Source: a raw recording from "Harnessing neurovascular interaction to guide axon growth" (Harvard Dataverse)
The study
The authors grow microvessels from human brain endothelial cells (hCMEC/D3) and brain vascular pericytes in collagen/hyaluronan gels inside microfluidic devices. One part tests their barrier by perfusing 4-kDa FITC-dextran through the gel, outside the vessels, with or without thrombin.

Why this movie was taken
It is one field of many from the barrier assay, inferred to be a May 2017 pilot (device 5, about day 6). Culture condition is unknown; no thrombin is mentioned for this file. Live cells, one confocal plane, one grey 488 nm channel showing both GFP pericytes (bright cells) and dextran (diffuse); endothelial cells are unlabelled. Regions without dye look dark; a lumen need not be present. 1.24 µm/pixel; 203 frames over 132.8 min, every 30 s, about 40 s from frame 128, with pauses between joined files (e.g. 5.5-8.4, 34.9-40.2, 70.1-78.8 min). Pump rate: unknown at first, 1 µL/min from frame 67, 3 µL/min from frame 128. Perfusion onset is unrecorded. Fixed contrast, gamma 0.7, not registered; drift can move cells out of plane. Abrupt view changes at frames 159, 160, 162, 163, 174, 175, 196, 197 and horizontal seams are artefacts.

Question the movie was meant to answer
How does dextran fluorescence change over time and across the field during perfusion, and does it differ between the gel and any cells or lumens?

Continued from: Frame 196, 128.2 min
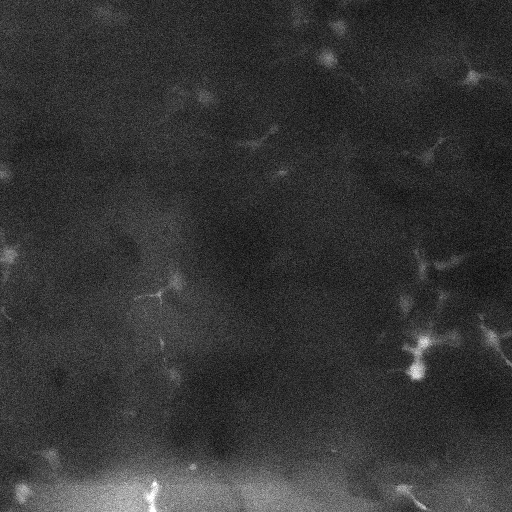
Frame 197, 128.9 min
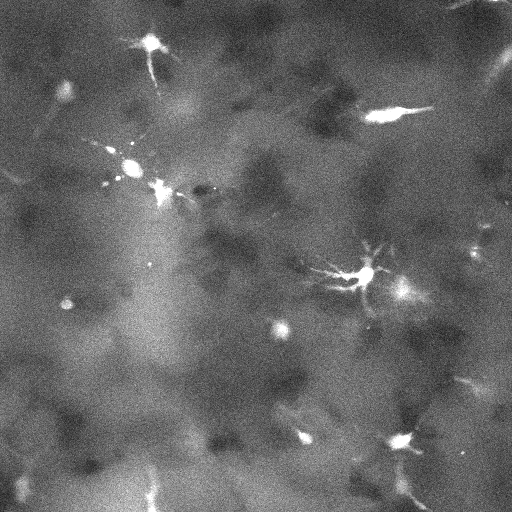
The second wave of dextran is still entering the gel. The recording has returned to the level seen at 127.5 min, so the exchange of pericytes is not migration, but the matrix there is now about 16% brighter than less than two minutes earlier. All parts of the field have gained, the side where the wave entered and the middle most, the side beyond the arcing pericytes about 10%. Comparison within the same level makes this genuine loading rather than an effect of the excursion.

The fan-shaped, elongated and bead-ringed pericytes are all back. The upright process and the lower pericyte's tail occupy nearly the same places as in the previous strip, confirming that it showed this level.

Dextran remains patchy. The dark area at the elongated pericyte's blunt end and the small spot beside the beaded pair keep the same contrast although the gel around them brightens, as cells excluding tracer would, but no wall marks a lumen. The straight-edged band of gel below the beaded pair is brightest; a preferred flow path could do this, though a shadow or edge in the device could also shape it.

Beads persist around the compact body without a clear sign of advancing fragmentation, while the fan-shaped cell keeps its processes.

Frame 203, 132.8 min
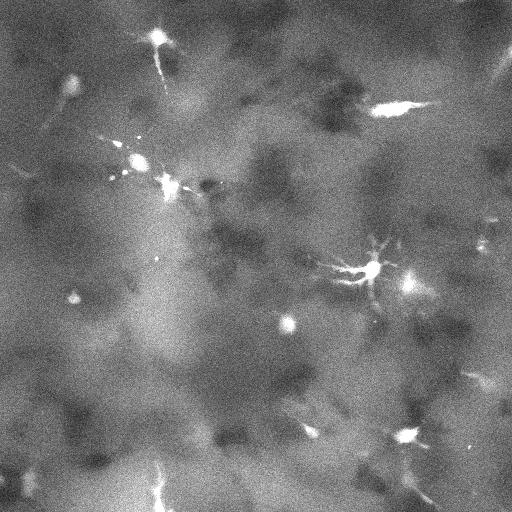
The second wave of dextran crosses the rest of the field. The matrix brightens by about a fifth in four minutes at 3 µL/min. The gel where the wave entered is levelling off, while the gel beyond the arcing pericytes climbs by about a third. Since it began, the midpoint of the rise has crossed roughly 480 µm in some 3.5 minutes, about 2 µm/s and at an even pace. Diffusion at about 100 µm²/s would need nearer 20 minutes and would slow with distance, so interstitial flow probably carries this wave.

The pericytes shift the same way by roughly 10 µm, about half of it in one step between 129.5 and 130.2 min and the rest in smaller ones. Such synchrony fits gel slippage under flow, device movement or stage drift rather than migration.

The small spot beside the beaded pair and the dark patches travel with the tissue and keep their contrast, brightening only in proportion to the gel. The patch at the elongated pericyte's blunt end now looks more lobed, perhaps several unlabelled cells coming nearer focus, though dense matrix could look similar. No wall appears, so the recording ends with persistent relative exclusion but no identifiable lumen and no direct test of a vessel barrier.

The larger beads around the compact body keep their pattern, and the fan-shaped cell keeps its processes, so no new fragmentation is clear.

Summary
Pericytes and unlabelled endothelial cells share a porous gel into which 4-kDa dextran spreads. Loading comes in two phases. From about 9 min a broad, soft wave enters beyond the arcing pericytes and crosses the field over about six minutes, slowing as it goes; the gel then fills steadily. Loading slows before the pump is set to 1 µL/min, picks up modestly afterwards, does not change at 3 µL/min, and nearly levels off by about 110 min.

From about 120 min a second, much faster wave enters from the opposite side, raises the matrix signal by about 75% within some 12 minutes and reverses the gradient. Other fields of the same device surge at nearly the same time without any recorded pump change, so supply or flow path probably changed device-wide.

The views from 104.5 min onward are the original field; the brief dim excursions show another depth. Pericytes move together, partly in abrupt steps and partly alongside the second wave, indicating gel or stage displacement rather than migration.

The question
Largely answered for the gel, not for vessels. Dextran signal in the gel rises about fifteenfold over the recording (0.0 to 132.8 min), first from the arcing-pericyte side, at the end from the other. The late wave crosses at about 2 µm/s, too fast for diffusion alone, so flow probably carries it; the early wave is compatible with diffusion.

Local differences are clear. A patch beside the elongated pericyte, one beside the former upright pericyte and a 17-µm spot beside the beaded pair stay at about 45%, 65% and 40% of the surrounding signal from 83.5 min to the end and move with the tissue. They brighten in proportion to the gel, even during the fast wave, so they are relatively dark and not dye-free: out-of-focus dye, or rapid partial entry, contributes. Unlabelled cells excluding dye are plausible. No wall identifies a lumen, so vessel barrier function is not tested. Depth drift and unknown perfusion onset limit absolute rates.

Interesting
1. The second wave (visible at 127.5-132.8 min) starts after the recording pause near 116 min, together with a shared sideways shift of the tissue. A sudden opening of a flow path or leak around the gel could do both. Moderate to high confidence that it is real, low on its cause. Test with pressure and flow logs, fiducial beads and imaging of the supply channels.

2. The branched pericyte has continuous processes at 0.0 min, knobbly ones at 60.5 and isolated beads by 103.2, while its body stays bright and the fan-shaped neighbour keeps continuous processes. A pericyte process in another field of this device goes from continuous to beaded as well. Degeneration is likelier than focus alone, with moderate confidence because focus drifts. Test with z-stacks, death dyes and low-light controls.

3. The dark patch at the elongated pericyte's blunt end looks lobed by 132.8 min. It could be an endothelial cluster or cord touching a pericyte. Low to moderate confidence, because dense matrix or shading could look similar. The bright band below the beaded pair is less telling: it has straight edges and recurs at another depth, so device geometry may shape it. Test with CD31 and nuclear labels, collagen reflectance, z-stacks and a spectrally distinct dextran.

